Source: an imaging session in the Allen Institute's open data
# A visual cortex neuron that fires for zebra noise and almost ignores a film

For an hour, one neuron in a mouse's primary visual cortex behaved almost as if it had a switch. Whenever the screen showed "zebra noise", a synthetic movie of shifting black and white stripes, its cell body produced about 20 calcium events a minute. Whenever the screen showed scenes from a feature film, it produced about two, no more than on a grey screen.

Most of its recorded synapses had no such switch. Glutamate kept arriving on the dendrites during the film, and most of the inputs followed the film repeatably. Their average activity was only about a quarter higher in zebra noise, and four of the 23 sites supplied most of that rise. This cell tends to fire when a few inputs surge within a largely uncoordinated stream, and both the right stimulus and running strengthen the part of that stream that follows the movie.

## The cell and the experiment

A pyramidal neuron in layer 2/3 of visual cortex receives thousands of excitatory synapses. Its basal dendrites spread around the cell body and collect input largely from layer 4 and neighbouring cells. Its apical dendrites climb towards the surface, where axons from other cortical areas and the thalamus also run. Each synapse delivers small puffs of glutamate, and the cell turns their combined effect, less inhibition, into spikes.

Here both ends of that conversion were watched together in a 16-week-old male mouse. The neuron carried a green glutamate sensor, iGluSnFR4f, which can resolve release at single synapses (Aggarwal and colleagues, Nature Methods, 2025). It also carried a red calcium sensor, RCaMP3. A fast two-photon microscope sampled two depths at roughly 100 to 200 times a second. One plane, 108 µm deep, held the cell body and 15 input sites on nearby dendrites. The other, 46 µm deep, held eight more sites. I call these basal and apical from their depth, assume that all belong to the targeted cell, and take it to be pyramidal from its spiny dendrites.

Each site is probably one synapse or a few. Five pairs of spots less than 1 µm apart shared their signals and are counted once each. A calcium event means that the cell body's red fluorescence jumped by at least 40% of its resting level, nearly five times the noise. Such events probably reflect bursts, and single spikes may be missed.

The mouse had no task. It saw five showings each of a five-minute zebra movie, three minutes of clips from Touch of Evil, and shuffled versions of those clips. Gratings drifting in eight directions were interleaved. The mouse ran for 68% of the session, typically at about 40 cm/s. Glutamate rose about 0.1 s after a grating appeared, and responses to repeated zebra movies lined up to within one frame, so the stimulus and neural clocks agree.

## The cell body fires mainly for one kind of movie

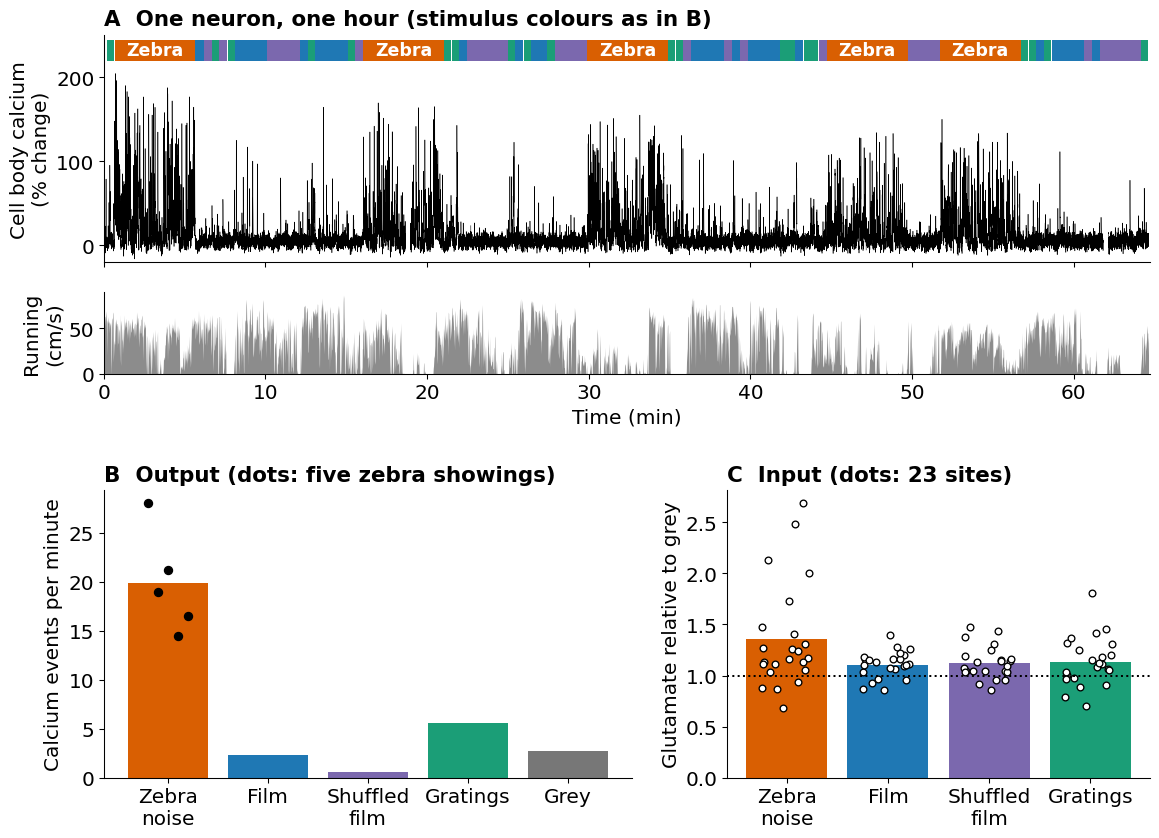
Zebra noise filled 39% of the session and drew 478 of the cell's 561 events, or 85%. The cell produced 19.8 events a minute in zebra noise, 5.6 for gratings, 2.8 on grey, 2.3 for the film and 0.6 for the shuffled film. Its weakest zebra showing, at 14.5 a minute, beat the best of all 30 film and shuffled showings, at 6.1. Looser or stricter definitions of an event left zebra noise between seven and eleven times as effective as the film.

The cell was responding to particular moments. An event in one zebra showing recurred within 0.2 s of the same frame in another showing 36% of the time, against 13% by chance. Its calcium trace correlated between showings at 0.38 for zebra noise, 0.22 for the film and zero for the shuffled film. Its rare film responses were therefore visual too.

Running does not explain the preference. The mouse ran more during the film than during zebra noise (86% against 64% of the time), and during running alone the rates were 24.7 in zebra noise and 2.6 in the film. Movement of the tissue and stray screen light are also unlikely causes, because the cell body's green fluorescence changed by just 2% during red jumps averaging 69%. The first zebra showing was the most effective, at 28 events a minute. The later decline could reflect habituation, less running in the middle three showings, or bleaching, since the resting red signal faded by about a quarter over the hour.

Why this movie? Other work offers two candidates. Patterns that mix many orientations release mouse visual cortex from suppression by the surrounding image (Balla and colleagues, Nature Communications, 2025). Natural surroundings do the opposite, hyperpolarising cells just when they would otherwise fire (Pecka and colleagues, Neuron, 2014). A plainer possibility is that zebra noise put strong moving edges in this cell's patch of visual space more often. The movies also differed in displayed size, so the result does not show a preference for artificial images as such.

## Four inputs carry most of the preference

Relative to grey, glutamate averaged over the 23 sites was 36% higher in zebra noise, 11% higher in the film and about 13% higher in the shuffled film. Zebra noise thus delivered 23% more than the film. This probably understates the true change, because measurement noise adds a floor to these signals.

The increase was concentrated. Four sites, three basal and one apical, were 1.6 to 2.2 times as active in zebra noise as in the film, and each kept that preference across all five showings. They supplied 76% of the net increase. The other 19 together rose by 7%. Nor were the inputs blind to the film: 15 sites followed it repeatably, compared with 19 for zebra noise and eight for the shuffled film.

The pooled input's moment-to-moment swings also grew by about a quarter, in step with its average. Peaks that it reached 1% of the time in the film were reached 3.8% of the time in zebra noise, as expected from simply scaling it up by 23%. Scrambling the timing between sites still left 3.1%, so these peaks needed little synchrony.

What grew more was the small part of the signal that repeated from showing to showing, about 12% of its variance in zebra noise and 4% in the film. This part's swings were 2.1 times as large in zebra noise as in the film, and five times as large as in the shuffled film. That is the order in which the movies drove the cell. From film to zebra noise they grew 3.9-fold at the four sites and 1.6-fold at the rest.

The spike threshold probably magnifies these differences. A cell that sits below threshold fires only on the tops of its input fluctuations, so a modest rise in input can raise firing steeply. How much selectivity the cell itself adds is uncertain, however. The cell body's repeatable swings grew threefold, not reliably more than the pooled input's and no more than those of the four sites. Peak counts also fail to explain why the shuffled film was so ineffective, since it produced as many input peaks as the intact film.

## Firing rides on a brief surge led by a few sites

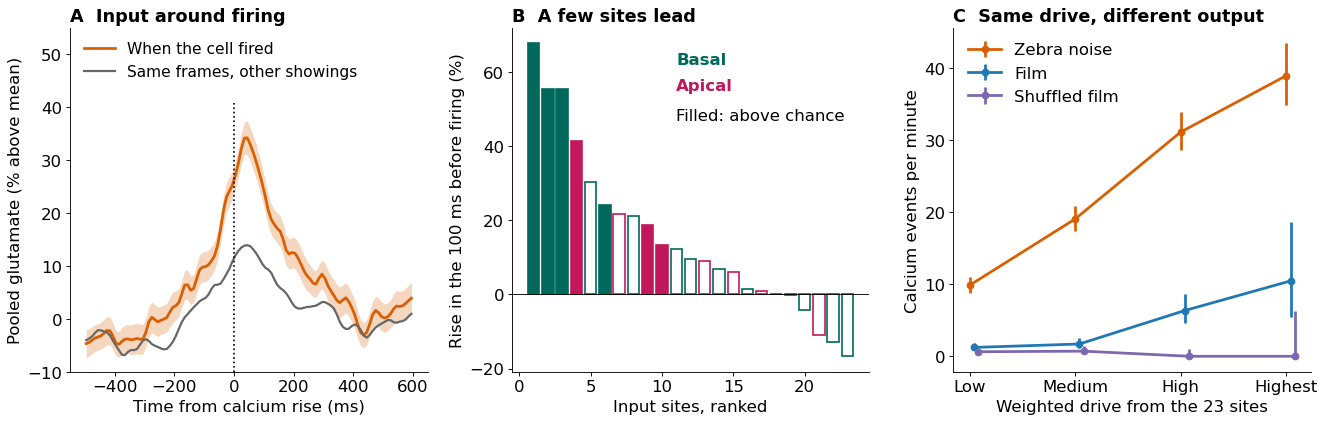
Averaged over events in zebra noise, pooled glutamate climbed to 34% above its mean, in a surge about 200 ms wide at half height. It was already 17% above the mean in the 100 ms before calcium rose, and it peaked about 45 ms afterwards. At the same movie frames in other showings, the surge reached only 14%. The stimulus therefore sets up an opportunity, and something that varies between showings, including the mouse's state, helps decide whether the cell takes it.

Seven sites rose above chance before events. Four stood out, with rises of 41 to 68%, while the median site rose by about 9%. Three of these four leaders were among the four strong zebra-preferring sites. The match was imperfect: one zebra-preferring site gave no warning of firing, and one leader barely distinguished the movies. The full ranking of sites was only moderately stable between early and late showings, with a correlation of about 0.4.

Together, the 23 sites carried modest information about when the cell would fire. In showings held out for testing, a weighted sum of them ranked a pre-event moment above an ordinary moment 65% of the time, where chance is about 50%. The basal sites alone achieved 64% and the apical sites 56%. That fits the finding that these cells keep their orientation tuning after losing the apical tuft (Park and colleagues, Nature Communications, 2019), but here the whole basal advantage rested on three leading sites.

The same weighted sum failed to predict the cell's silence. It forecast about 15 events a minute during the film, where the cell gave two. At every level of measured drive, the cell fired far more in zebra noise. Stronger inhibition during the film could cause this. So could the thousands of excitatory synapses that went unseen, and with so small a sample that explanation is sufficient. Likewise, the leading sites need not be strong synapses. They may simply belong to a larger group of neurons that become active together.

## Inputs keep their own preferences, whoever their neighbours are

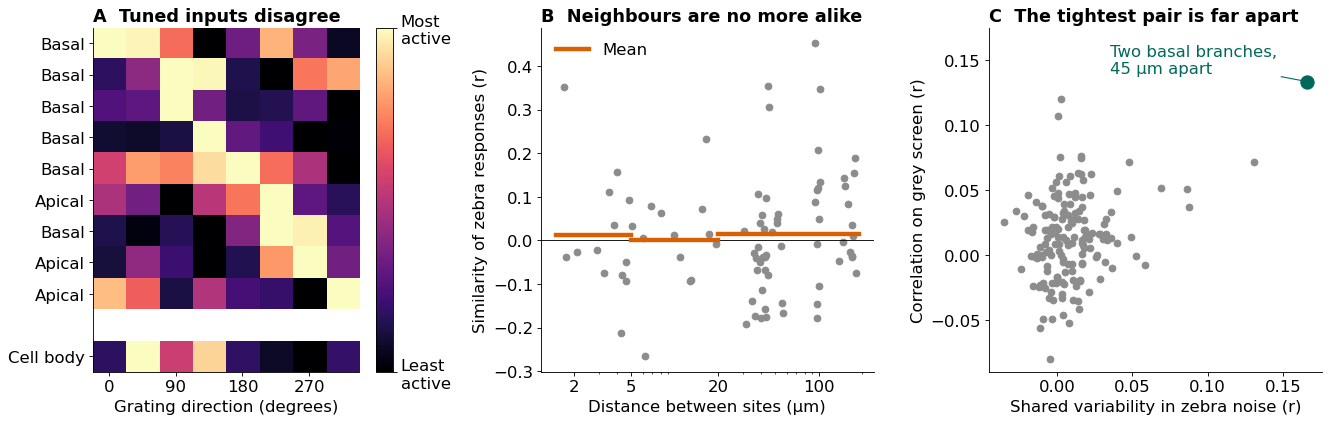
Gratings showed how varied the inputs are. Sixteen sites followed the passage of individual bars, twice a second. Nine changed their average activity with direction, and their favourites covered seven of the eight directions. The cell body was broadly tuned, giving 20 of its 30 grating events to three adjacent directions, from 45° to 135°. Even those directions drew an event on only 17 of 60 trials. Three of the nine tuned inputs peaked in that range, about what chance would give.

These preferences lasted. Sites that were tuned in the first half of the grating trials had much the same tuning in the second half, with a median correlation of 0.81. Zebra responses were noisy, typically correlating at only 0.1 between single showings, yet they were distinctive. For 17 of the 19 responsive sites, the first showing's response best matched that same site's response in the last showing, 51 minutes later.

Position said almost nothing about preference. Sites within 5 µm of each other had zebra responses that correlated at 0.01 on average, after allowing for noise. Sites more than 20 µm apart gave about 0.02, and apical–basal pairs gave 0.03. The independence of close neighbours also argues against a shared haze of background glutamate as the source of these signals.

The probable reason is that adjacent synapses are supplied by different axons with different receptive fields. Intermingled preferences are known on these dendrites (Jia and colleagues, Nature, 2010), although clustering by receptive field has also been reported (Iacaruso and colleagues, Nature, 2017). With only 13 close pairs, weak clustering could be missed here. Any true clusters smaller than a micrometre would have been counted as single sites.

## Two distant inputs stay coupled without a stimulus

Most inputs also fluctuated almost independently from trial to trial. With the repeatable zebra response removed, the median pair correlated at 0.01, although measurement noise shrinks all such values. The most tightly coupled pair sat on two different basal branches, 45 µm apart. These two sites correlated at 0.17 in zebra noise, 0.15 in the film and 0.13 on the grey screen, where they were again the strongest pair. Their coupling survived when the mouse stood still and when the signal shared with other basal sites was discounted.

One member of the pair led the other by 10 to 30 ms in every quarter of the session. That member was also the most dependable herald of the cell's own firing, rising by about 55% before events both in zebra noise and outside it. My guess is that the two synapses come from a small interconnected group of neurons with which this cell tends to fire. One axon making two contacts fits less well, because their repeatable zebra responses correlated at only 0.3 after allowing for noise.

More generally, pairs that fluctuated together in zebra noise tended to do so on grey, with a correlation of 0.32 across 158 pairs. Without the two strongest pairs this fell to 0.17, within chance. The evidence favours a few persistent partnerships more than a pattern shared across the whole tree. Grey periods were also mostly one-second gaps between gratings, so they may contain after-effects of vision as well as spontaneous activity.

## Running amplifies the signal before it reaches the cell

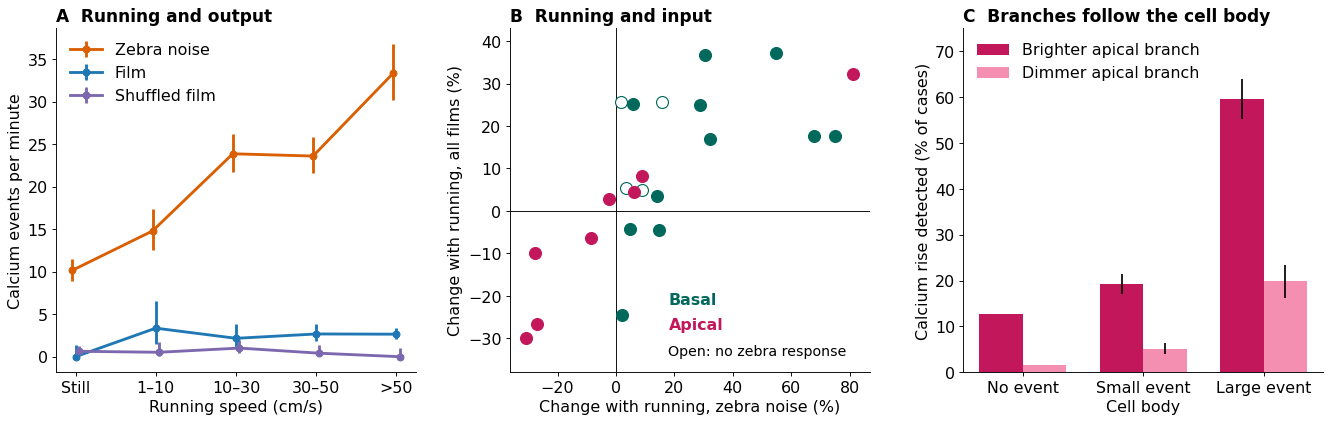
In zebra noise the cell gave 10 events a minute when the mouse was still and 34 when it ran faster than 50 cm/s. On identical movie frames, running raised the rate 2.3-fold. Running could not make the film effective, and the rate there stayed near two or three events a minute even at the highest speeds.

Part of this gain was already present in the arriving glutamate. During running, the repeatable zebra response was 1.7 times as large at basal sites (95% interval 1.4 to 2.1) and 1.6 times as large at apical sites (1.2 to 2.2). Average glutamate at the visually responsive basal sites rose by 30% with running in zebra noise and not at all on grey. Running is known to boost excitatory cells more in light than in darkness, although in that work, unlike here, a grey screen was enough (Pakan and colleagues, eLife, 2016). The cell probably inherits much of its gain from presynaptic neurons that are themselves boosted.

Individual inputs disagreed about running. Across the movies, ten sites became more active, nine of them basal, and four became less active, three of them apical. Changes ranged from a 30% fall to a 59% rise. Each site's change in zebra noise resembled its change in the films, with a correlation of about 0.7. Running may therefore alter which inputs the cell hears most.

That last reading is less secure than the gain. Resting brightness shifted in the same direction as activity, and two sites with no detectable visual response also rose, so small movements of the brain may contribute. Pupil size and gaze were not available, so running here also stands for arousal and any accompanying eye movements.

## The cell's events reach its apical branches

Two apical branches, about 100 µm apart, gave usable calcium signals, and both followed the cell body. During its large events, which roughly doubled its fluorescence, a calcium rise was detected 60% of the time in the brighter branch and 20% in the dimmer. For events half that size the figures were 19% and 5%, against 13% and 2% between events. The green signal at those spots did not rise, so this was not leakage from the glutamate sensor.

Spikes probably travel back into the apical tree and open calcium channels there, with stronger bursts opening more. In deeper pyramidal cells, some calcium events are lost between cell body and tuft (Francioni and colleagues, eLife, 2019). Whether that happens here is unknown. Only rises of several times the resting level registered in these faint branches, and a branch that followed the cell body in simple proportion could give the same detection rates.

## What this cell suggests

This is one neuron in one mouse, seen through 23 of its more active input sites. Within that limit, its inputs were diverse, stable and nearly independent, and they went on reporting a film to which the cell body rarely responded. Output tended to come during brief surges at a few sites, most often in zebra noise and most of all during running. Whether selective excitation and the spike threshold alone keep the cell quiet during the film, or inhibition helps, is the main question that these glutamate and calcium signals leave open.

